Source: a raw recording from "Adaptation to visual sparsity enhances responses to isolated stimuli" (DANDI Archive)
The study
The authors image genetically targeted neurons of the Drosophila motion-vision pathways in living, head-fixed flies viewing light and dark patterns, and ask how the neurons adapt to stimulus sparsity, that is, whether contrast changes are rare and isolated or dense.

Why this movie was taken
It is one of many recordings across cell types (here Tm2, OFF-pathway medulla cells), collected to compare their responses to such stimuli; it was not chosen for what it shows. Female, 2-7 days old, genotype w+; R28D05AD_UASGC6f; R82F12DBD_+, expressing GCaMP6f (brighter = more calcium). One optic-lobe plane. Top: fluorescence, fixed contrast. Bottom: difference from each pixel's clip median (grey none, white brighter, black dimmer). First minute of 15 min: 195 frames, 0 to 59.69 s, about 0.31 s apart, each averaging 4 raw frames at the stated 13 frames/s (the file also carries a conflicting 3). Stimulus identity and times, and scale, are not recorded. Background subtracted, smoothed, enlarged 2x; bleaching not corrected. Large alignment jumps were undone in 19 raw frames; remaining whole-image jumps are not neural activity. Paired black and white edges may be tissue motion, speckle is photon noise, faint stripes may be stray stimulus light. The view may be rotated or mirrored.

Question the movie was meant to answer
Does Tm2 fluorescence change during this minute, where and when, and can any change be told apart from tissue motion?

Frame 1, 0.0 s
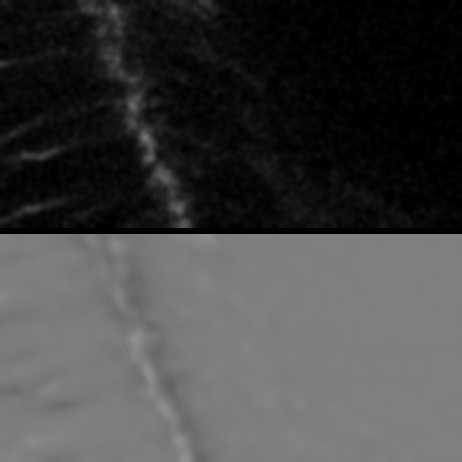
Tm2 cells are columnar neurons of the fly's OFF pathway, with roughly one per column so that the array maps visual space. From other work, photoreceptors drive lamina cells, chiefly L2 for Tm2, and Tm2 dendrites in the outer medulla pass on mainly light decrements. Its cholinergic axon crosses the inner chiasm to the lobula, where it helps supply the direction-selective T5 cells. Depolarization opens calcium channels, so GCaMP6f brightens with activity, although its kinetics and the 0.31 s sampling blur fast transients. The experiment asks how these responses adapt when contrast changes are rare or dense.

Here the Tm2 processes form a beaded, continuous band, with several thin neurites approaching it from one side. This is probably a layer of axon terminals with its incoming axons, perhaps in the lobula, but the plane is not labelled and a medulla layer remains possible. A much fainter band on the far side may be another arbor layer or out-of-focus tissue.

The cells hold a modest, uneven baseline, which reflects expression and focus as well as calcium. Against the clip median, the band is lighter along one flank and darker along the other, as displaced tissue would look, so this frame does not establish activity.

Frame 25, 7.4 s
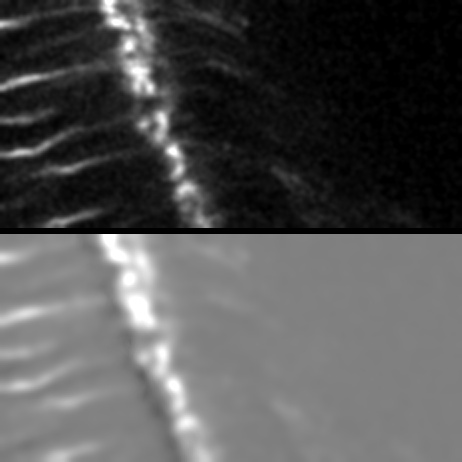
Tm2 fluorescence first swells slowly in the arbors and neurites, subsides, then surges at 7.4 s, probably as calcium enters across many columns. The neurites brighten ahead of the arbors over the first second. Both keep climbing to about 1.5 to 1.8 times their clip medians at 3.7 s, and by 6.2 s they are nearly back. A rise lasting seconds looks like a sustained change in input, perhaps at the start of the display, rather than a brief response. A one-frame dip at 4.3 s could be a focus change.

The tissue also shifts sideways, and the beads sharpen by 3.7 s, so focus contributes to this slow phase. The last rise is different: the layer more than doubles between 7.1 and 7.4 s, far exceeding the thin dark flank. The end farther from a hooked bead gains nearly threefold while the hooked bead's end lags. A light decrement reaching those columns first, relayed by L2, would fit, but the stimulus is unknown. A jump just before this frame leaves some axial contribution possible.

Fine processes now seem to continue past the band and curve away, which weakens my suggestion of lobula terminals; this may be a proximal medulla layer with axons leaving toward the chiasm.

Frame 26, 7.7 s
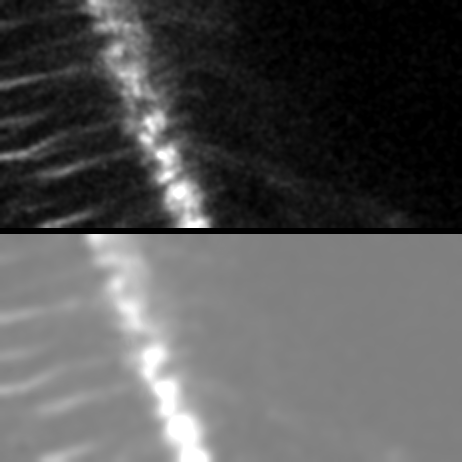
The Tm2 array still holds raised calcium, and the surge has probably spread along the layer. The tissue has slid back toward the incoming neurites and the dark flank has gone, yet the layer remains brighter than its clip median along its whole length. With no paired dark edge, sideways displacement alone cannot explain that excess, which strengthens the case for a shared calcium rise across columns.

The two ends diverge. When the shift is undone, the arbors farther from the hooked bead slip slightly from their 7.4 s level, while those at the hooked bead's end climb from less than twice to nearly four times their median. Most neurites fade. Columns at one end could be clearing calcium while those at the other respond later, as a stimulus crossing the visual field would cause. A tilt or axial shift probably shares in it, because the beads change arrangement and a faint second process appears beside one neurite, but it would have to double the signal at one end. One frame cannot decide between them.

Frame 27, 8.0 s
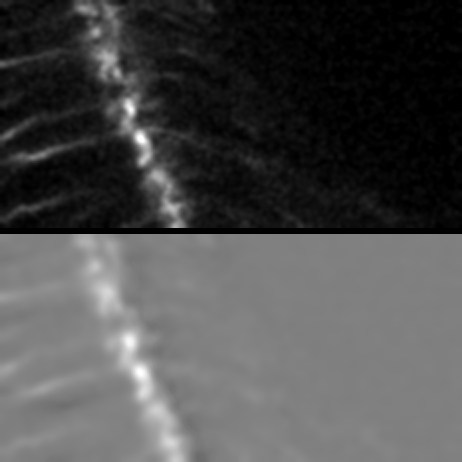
The Tm2 arbors are probably starting to clear calcium after the surge. The whole layer dims within about 0.3 s, but it stays above its clip median along its length. A fall this fast is plausible for GCaMP6f once calcium entry slows, as pumps and buffers remove calcium from small neurites. Loss of focus alone fits poorly, because several beads and fine processes sharpen as the layer dims.

The tissue has also jumped toward the incoming neurites and along the layer, and a faint dark flank has returned. When the beads are matched across that jump, the arbors that were brightest lose most, while those near the middle stay bright and the neurites fade less. Columns may be recovering at different rates, but a shallower or tilted plane cutting fewer arbors would also thin the layer this way, so the size of the decline is uncertain.

One incoming neurite now lines up with a fine process curving away beyond the layer, which strengthens the case for a medulla layer with axons leaving it.

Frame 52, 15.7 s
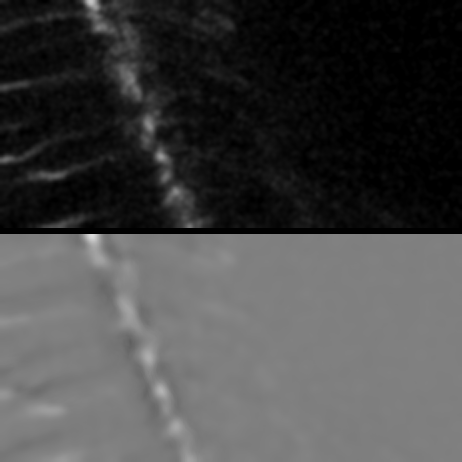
The Tm2 array probably takes in calcium a second time, again along its whole layer. After 8.0 s the arbors fade unevenly to a low at 11.7 s, consistent with calcium clearance. By 13.2 s the beads from the middle of the layer to the hooked bead's end are much brighter, at about twice their median, while the opposite end is still dim. At 13.5 s that end joins in at nearly three times its median, and most incoming neurites brighten too. By 14.5 s most of the gain has gone. The same beads can be followed with only a small shift, so sideways motion cannot explain this rise and fall.

The order is the reverse of the 7.4 s surge, which began at the end farther from the hooked bead. A fixed tilt would favour one end, whereas a light decrement crossing visual space in the opposite direction would recruit the columns in the opposite order, so sequential recruitment is now the better reading, though still a guess.

By 15.7 s the tissue has shifted away from the incoming neurites and along the layer. Dark flanks border it, so its remaining bright core and the bright arbor entering at the edge are not evidence of new activity.

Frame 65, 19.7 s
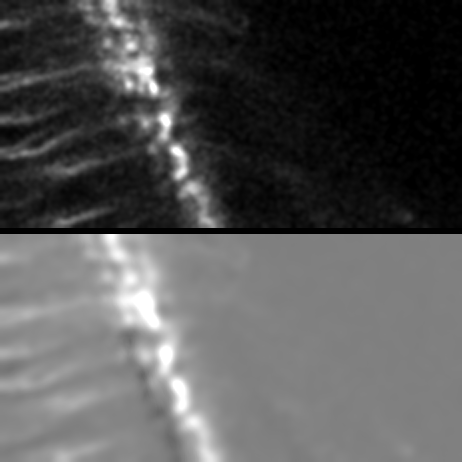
The Tm2 array probably takes in calcium across its visible columns again, in a surge like those at 7.7 and 13.5 s. After a modest partial brightening at 17.8 to 18.5 s, the layer is dim again at 19.1 and 19.4 s. By 19.7 s arbors along its whole length stand at about 2.5 times their median, and the incoming neurites at about twice theirs.

The best control is 17.8 s, when the tissue lay in nearly the same place with the hooked bead and neurites in view, yet the layer was close to its median. Displacement to this position therefore does not itself produce the brightness, although a small focus difference remains, because extra small arbors face the neurites now. The thin dark flank shows some sideways shift, far too little to balance the gain. The faint processes beyond the layer brighten little, so the signal is concentrated in the arbors and incoming neurites. The end farther from the hooked bead gains most, as at 7.4 s.

The surges peaking at 7.7, 13.5 and 19.7 s are about 6 s apart, which hints at a repeating visual drive; the slow early swell does not belong to this series. The stimulus is unknown, and the tissue moves just before this surge, though not before the one at 13.5 s.

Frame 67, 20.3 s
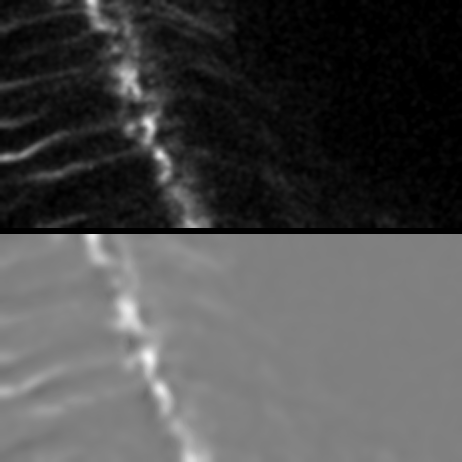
The Tm2 array is probably clearing calcium from the 19.7 s surge, with its columns falling together. The cleanest evidence comes at 20.0 s: the layer has barely moved, and the hooked bead and its neighbours keep their shapes, yet they and most incoming neurites are dimmer. Sideways motion cannot produce that first drop. By 20.3 s the arbors dim further but stay above their clip median along the layer, so recovery is incomplete. A fall within about 0.6 s resembles the one after 7.4 s and fits calcium removal once entry slows.

Focus also contributes. The small arbors facing the neurites thin out by 20.0 s, then the tissue jumps toward the incoming neurites. One wavy neurite brightens and sharpens against the trend, and the faint processes beyond the layer become clearer, which suggests a changed plane rather than new activity. A similar jump followed the 7.4 s surge, so fly movement may accompany both responses.

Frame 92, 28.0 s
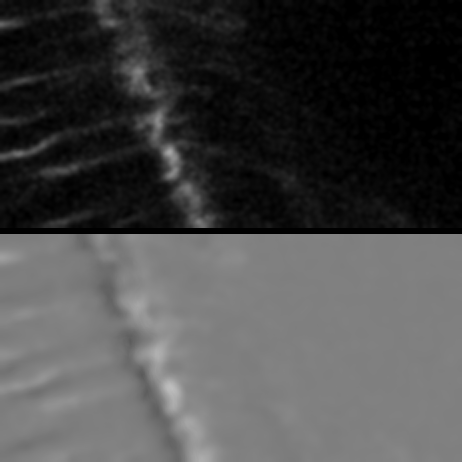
The Tm2 array probably takes in calcium across its columns once more, then clears most of it. The arbors settle near their median by 21.5 s and stay there until 24.9 s. At 25.2 s the beads at the hooked bead's end begin to brighten, and at 25.5 s the layer and nearly all the incoming neurites reach about twice their medians, most strongly from the middle toward the opposite end; by 26.8 s they have faded. As at 13.5 s, the hooked bead's end leads, although a jump between 24.9 and 25.2 s weakens that point.

This separates well from motion. At 28.0 s the hooked bead, its neighbours and the wavy neurite lie almost where they did at 25.5 s, with similar shapes, yet the layer is at its median. The dark flank and modest excess left at 28.0 s fit displacement. A large jump at 22.2 s changed the plane without a comparable surge, which weakens movement as a sufficient cause.

The hooked bead is slightly brighter than its neighbours at 24.0 s, within the range that focus could produce. The interval of about 6 s since 19.7 s strengthens the case for a repeating visual drive, probably involving light decrements relayed by L2.

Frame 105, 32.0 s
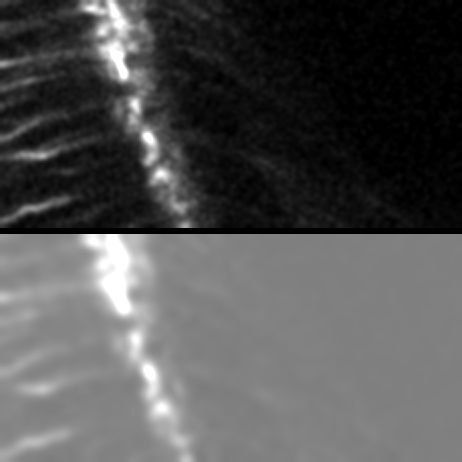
The Tm2 array probably takes in calcium across its visible columns again, after a quiet stretch in which one column responded almost alone. The arbors are still dim at 31.4 s. By 32.0 s the whole layer and most incoming neurites are far brighter, at about 2.6 times the median for the layer. The end farther from the hooked bead gains most, exceeding 3.5 times, with no dark flank to balance it. The tissue jumps toward the neurites at the same time, but it lay in nearly the same place at 29.2 and 30.8 s while the arbors were dim, so sideways displacement cannot explain the surge. Focus may still exaggerate it where extra small arbors appear.

Before this, the hooked bead reaches about 1.7 times its median at 30.2 s while its neighbours barely change, and it stays bright through the next shift. This is clearer than its slight lead at 24.0 s and looks more like local calcium entry than focus, perhaps because a different stimulus event reaches that column. The surge comes about 6 s after the last, further supporting a repeated visual drive.

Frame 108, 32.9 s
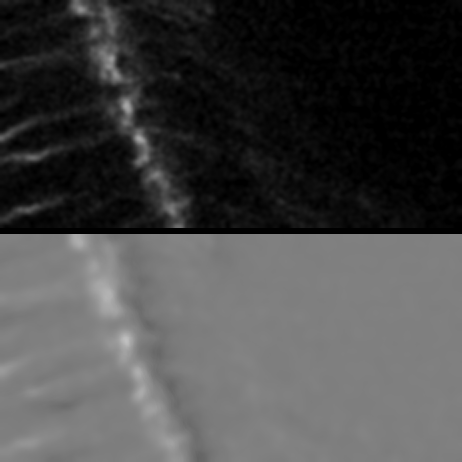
The Tm2 array is probably clearing calcium from the 32.0 s surge, and nearly all of it has faded within 0.9 s. The hooked bead and its neighbours keep their shapes while drifting slowly toward the incoming neurites, yet dim steadily after 32.3 s, so displacement alone cannot produce the fall. It explains the dark flank that develops, and it may add to the modest excess left along the layer.

The columns do not fall in step at first. By 32.3 s the end that surged most has dropped sharply, while the hooked bead stays bright and arbors at its end of the layer brighten slightly. A later calcium rise there is possible, but small arbors vanish from the opposite end in the same step, so a slight tilt or focus change probably shares the blame.

At 32.3 s a fine process curving beyond the layer, in line with the wavy neurite, becomes clearer and then fades, which again fits an axon leaving a medulla layer.

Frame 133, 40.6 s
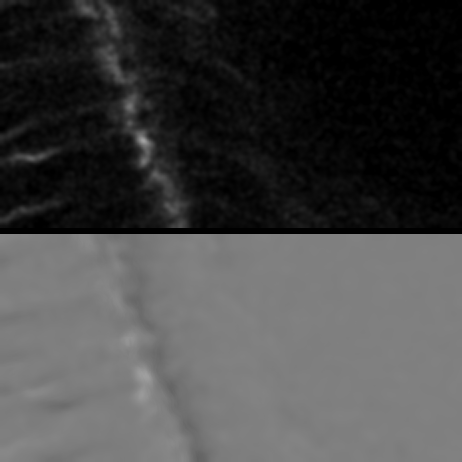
The Tm2 array probably takes in calcium along its whole layer again, in a surge that peaks at 37.8 s, about 6 s after the last. From 34.5 to 37.2 s the arbors stay low, apart from small fluctuations of the hooked bead. That bead brightened above its neighbours at 33.8 s, again behaving partly independently. At 37.5 s the arbors at the hooked bead's end brighten first, to about 1.5 times their median, while the opposite end is unchanged; at 37.8 s the whole layer stands at about twice its median and the neurites brighten with it. The beads and neurites can be matched across these three frames, which differ by only a modest shift, so sideways motion cannot supply the gain. The hooked bead's end led at 13.2 s too.

By 38.2 s much of the calcium has cleared. Several neurites look doubled then, probably because averaging spans a jump, so the rate of that fall is uncertain. By 39.4 s the tissue has shifted away from the incoming neurites, and a strong dark flank shows that displacement dominates the difference. By 40.6 s the whole array, the hooked bead included, has sunk below its median while the bead's shape is largely kept, consistent with completed clearance.

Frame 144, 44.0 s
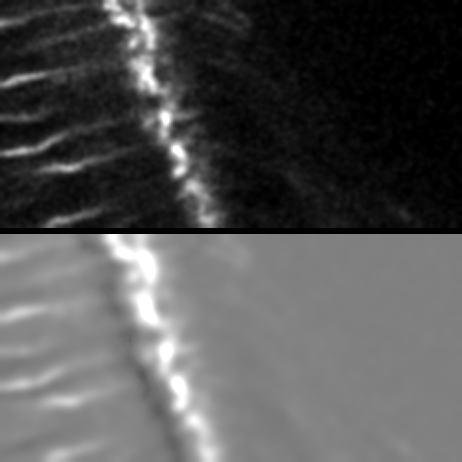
The Tm2 array probably takes in calcium across all its visible columns again, and this onset is the cleanest yet. Between 43.4 and 44.0 s the layer barely moves, and the hooked bead, its neighbours and the wavy neurite keep their shapes and places. Even so, the arbors brighten about threefold within 0.3 s along the whole layer, most at the end farther from the hooked bead, and the neurites a little over twofold. The tissue was similarly displaced at 41.8 s, with dim arbors, so the thin dark flank on the neurite side reflects displacement that cannot account for the gain. A small focus change may contribute, as a short process appears beside one bead.

Before this the arbors stay low, with jumps and a smear at 42.8 s. The neurites sharpen and brighten modestly by 43.4 s, ahead of the main arbor rise, which could be focus or early calcium.

The rise comes about 6 s after the 37.8 s surge and 12 s after the 32.0 s one, which it resembles in favouring the same end. Repeated visual drive remains likely. The last jump ended by 43.1 s, almost a second before, so movement does not closely precede this surge.

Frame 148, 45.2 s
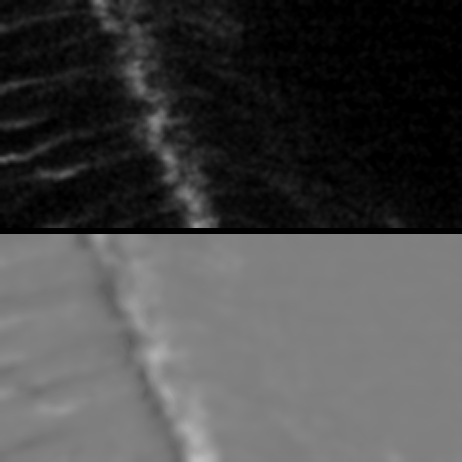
The Tm2 array is probably clearing calcium from the 44.0 s surge, quickly at first and then more slowly. The largest drop comes by 44.3 s, when arbors along the whole layer lose nearly half of their gain while the hooked bead, its neighbours and the short process beside one bead keep their shapes and nearly their places. With the onset just as still, sideways motion can explain neither the rise nor this first fall. About a quarter of the gain is left at 44.9 s. A sub-second decline fits GCaMP6f once calcium entry stops and pumps and buffers take over.

The columns recover almost together. At 44.6 s the hooked bead, its neighbours and the far end of the layer are all at about 1.4 to 1.5 times their medians. The two neurites nearest the hooked bead hold up a little better, although a small shift toward the neurites also sharpens those processes.

By 45.2 s the hooked bead has lost its crisp outline, so focus probably adds to the final dimming. The remaining excess is paired with a dark flank, and is mostly displacement.

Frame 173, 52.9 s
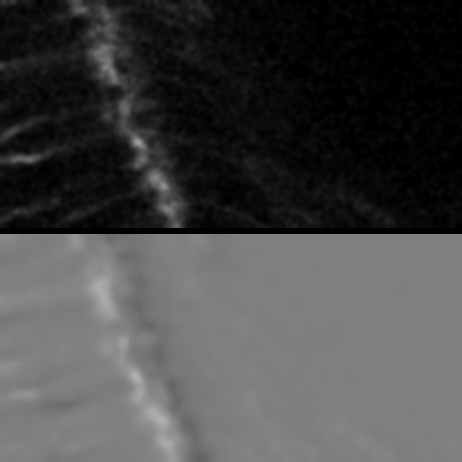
The Tm2 array probably takes in calcium along its whole layer once more, in a surge peaking at 49.8 s, about 6 s after the last. The arbors stay near or below their median from 46 to 49.2 s. At 49.5 s, in a frame smeared by a jump, the arbors at the hooked bead's end are already brighter while the rest are dim. At 49.8 s the layer is sharp and stands at about twice its median from end to end, with the neurites brightening alike. The tissue lies much as it did at 47.7 s, when the same hooked bead and neurites were dim, so sideways displacement cannot supply this gain. The fall is well under way by 50.2 s, and at 50.5 s a jump within the averaged frame doubles the layer.

After the surge the hooked bead and its neurite brighten again between 51.1 and 52.0 s, the bead to about 1.6 times its median, while the arbors on either side stay near theirs. Sideways motion cannot favour one column this way, but changes in the bead's outline suggest that focus adds to it.

By 52.9 s the tissue has moved toward the neurites, the bead is back near its median, and the dark far flank is displacement.

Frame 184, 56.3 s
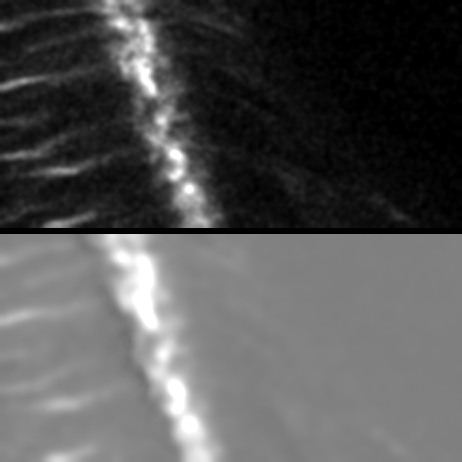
The Tm2 array probably takes in calcium across all its visible columns again, in a surge that follows several seconds near baseline. From 53.5 to 55.7 s the arbors stay low while the wavy neurite and its neighbours fluctuate modestly, partly with focus. At 56.0 s the end of the layer farther from the hooked bead begins to brighten while the rest is unchanged, and by 56.3 s arbors along the whole layer are about three times brighter. The hooked bead, its neighbours and the neurites lie almost where they were at 55.7 s, with similar shapes. The thin dark flank toward the neurites was already present while the arbors were dim, so displacement cannot supply the gain.

The neurites gain less than the arbors here, rather under twofold, which argues against a general brightness artefact and may mean that calcium entry is strongest near synapses. A slight focus change may add some small arbors.

The tissue has been steady since about 54.5 s, so this onset does not follow a jump, weakening movement as its trigger. It comes about 6 s after the 49.8 s surge, and its order is the opposite of that one, as if a stimulus crossed the visual field each way in turn.

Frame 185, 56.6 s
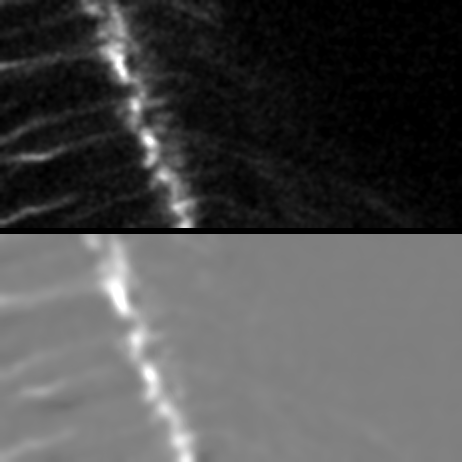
The Tm2 array probably still holds raised calcium and is starting to clear it, but a tissue jump makes the size of this 0.3 s decline uncertain. The whole layer moves toward the incoming neurites and along its own length, yet it stays above its clip median from end to end with almost no dark flank, so displacement alone cannot explain the remaining excess.

The columns do not change equally. The upper part of the hooked bead and the brightest arbor near the opposite end remain bright, while the hook's lower part and the round bead next to it dim. Clearance may have begun at different rates, but the diffuse small arbors facing the neurites nearly vanish and a short process beyond the layer sharpens, so a changed plane must contribute.

The jump follows the surge, as after 7.4 and 19.7 s. The fly may be moving in response to the same stimulus, although other surges, such as 44.0 s, faded without such a jump.

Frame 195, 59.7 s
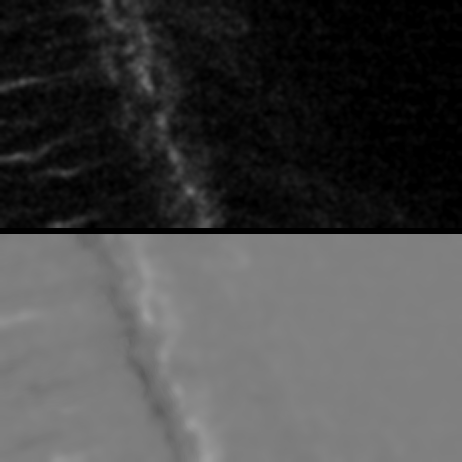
The Tm2 array probably clears most of the 56.3 s calcium surge within about a second, then settles near baseline. The layer has lost nearly all of its gain by 57.2 s. The hooked bead lies almost where it did at 56.6 s at 57.2, 58.2 and 59.1 s, yet it and its neighbours are much dimmer each time. Sideways displacement therefore cannot produce this decline. The neurites fall along with the arbors, by close to half between 56.6 and 57.2 s, so both compartments carry the calcium signal. The small rebound at 58.2 to 58.5 s accompanies sharper beads, so it is probably focus.

By 59.7 s the tissue has shifted away from the neurites and the hook is no longer recognisable among diffuse small arbors, so the changed plane accounts for some of this dimness.

Over the minute, nine surges from 7.7 to 56.3 s come about 6.1 s apart with none missing, and the end of the layer that brightens first or most alternates from one to the next. Tissue jumps are frequent and not tied to them. This supports a repeated visual drive, perhaps a stimulus crossing the visual field each way in turn. Without stimulus times, neither OFF selectivity nor adaptation can be shown.

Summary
Tm2 cells form a columnar array that, from other work, receives L2 input and helps supply T5 (PMC4496578). The movie shows their beaded arbors in one layer, probably in the medulla, with incoming neurites and fine processes continuing beyond it. GCaMP6f reports calcium there, which rises when depolarization opens calcium channels.

After a slow swell over the first four seconds, the array stays near a modest baseline broken by nine brief surges, peaking at 7.7, 13.5, 19.7, 25.5, 32.0, 37.8, 44.0, 49.8 and 56.3 s. They are about 6.1 s apart and none is missing. In each, the whole layer reaches about two to three times its median and loses at least half of its gain within about 0.5 s, as expected when calcium entry stops and pumps and buffers take over. The end that brightens first or most alternates from surge to surge. The 56.3 s surge is still strong, so the array shows no obvious rundown.

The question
Largely answered. Tm2 fluorescence changes, in the arbors and somewhat less in the incoming neurites, and the surges separate from sideways motion. When the shifts are undone, every surge remains; away from surges, jumps alter layer brightness by half at most, and jumps are no commoner before surges than elsewhere. The cleanest are 43.4 to 44.3 s and 55.7 to 56.3 s, when the beads hardly move, and 25.5 against 28.0 s, when the same beads lie alike but differ twofold. The residual signals at 45.2 and 59.7 s are mostly displacement. Another Tm2 fly, filmed for the same opening minute, surges within about 0.3 s of the same times, and an Mi1 fly at the same times or up to 0.6 s earlier. Shared timing across flies points to the display, not to fly movement. Small axial shifts still affect individual beads, and neither OFF selectivity nor adaptation can be judged without stimulus times.

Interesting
1. The surges sweep the layer in alternating order. Those at 13.5, 25.5, 37.8 and 49.8 s start at the hooked bead's end, while those at 7.7 and 56.3 s start at the other, and 19.7, 32.0 and 44.0 s are strongest there. A stimulus crossing visual space each way in turn would do this. I am fairly sure of the alternation, less of the cause, since each lead rests on one or two frames. Faster imaging aligned to stimulus position would test it.

2. The hooked bead brightens apart from its neighbours near 30.2, 33.8 and 52.0 s, off the 6 s rhythm. Its column may see another part of the stimulus, or have different input. Confidence is low to moderate, because focus changes too. Mapping receptive fields column by column, with volumetric imaging, would help.

3. The early swell is not part of the rhythm. The other Tm2 fly shows it too, while the Mi1 fly is dim from about 1.5 to 3.7 s and then flares at 4 to 5 s. Opposite behaviour in OFF and ON cells would fit a darker display that brightens near 4 s. Confidence is moderate; the stimulus log would settle it.

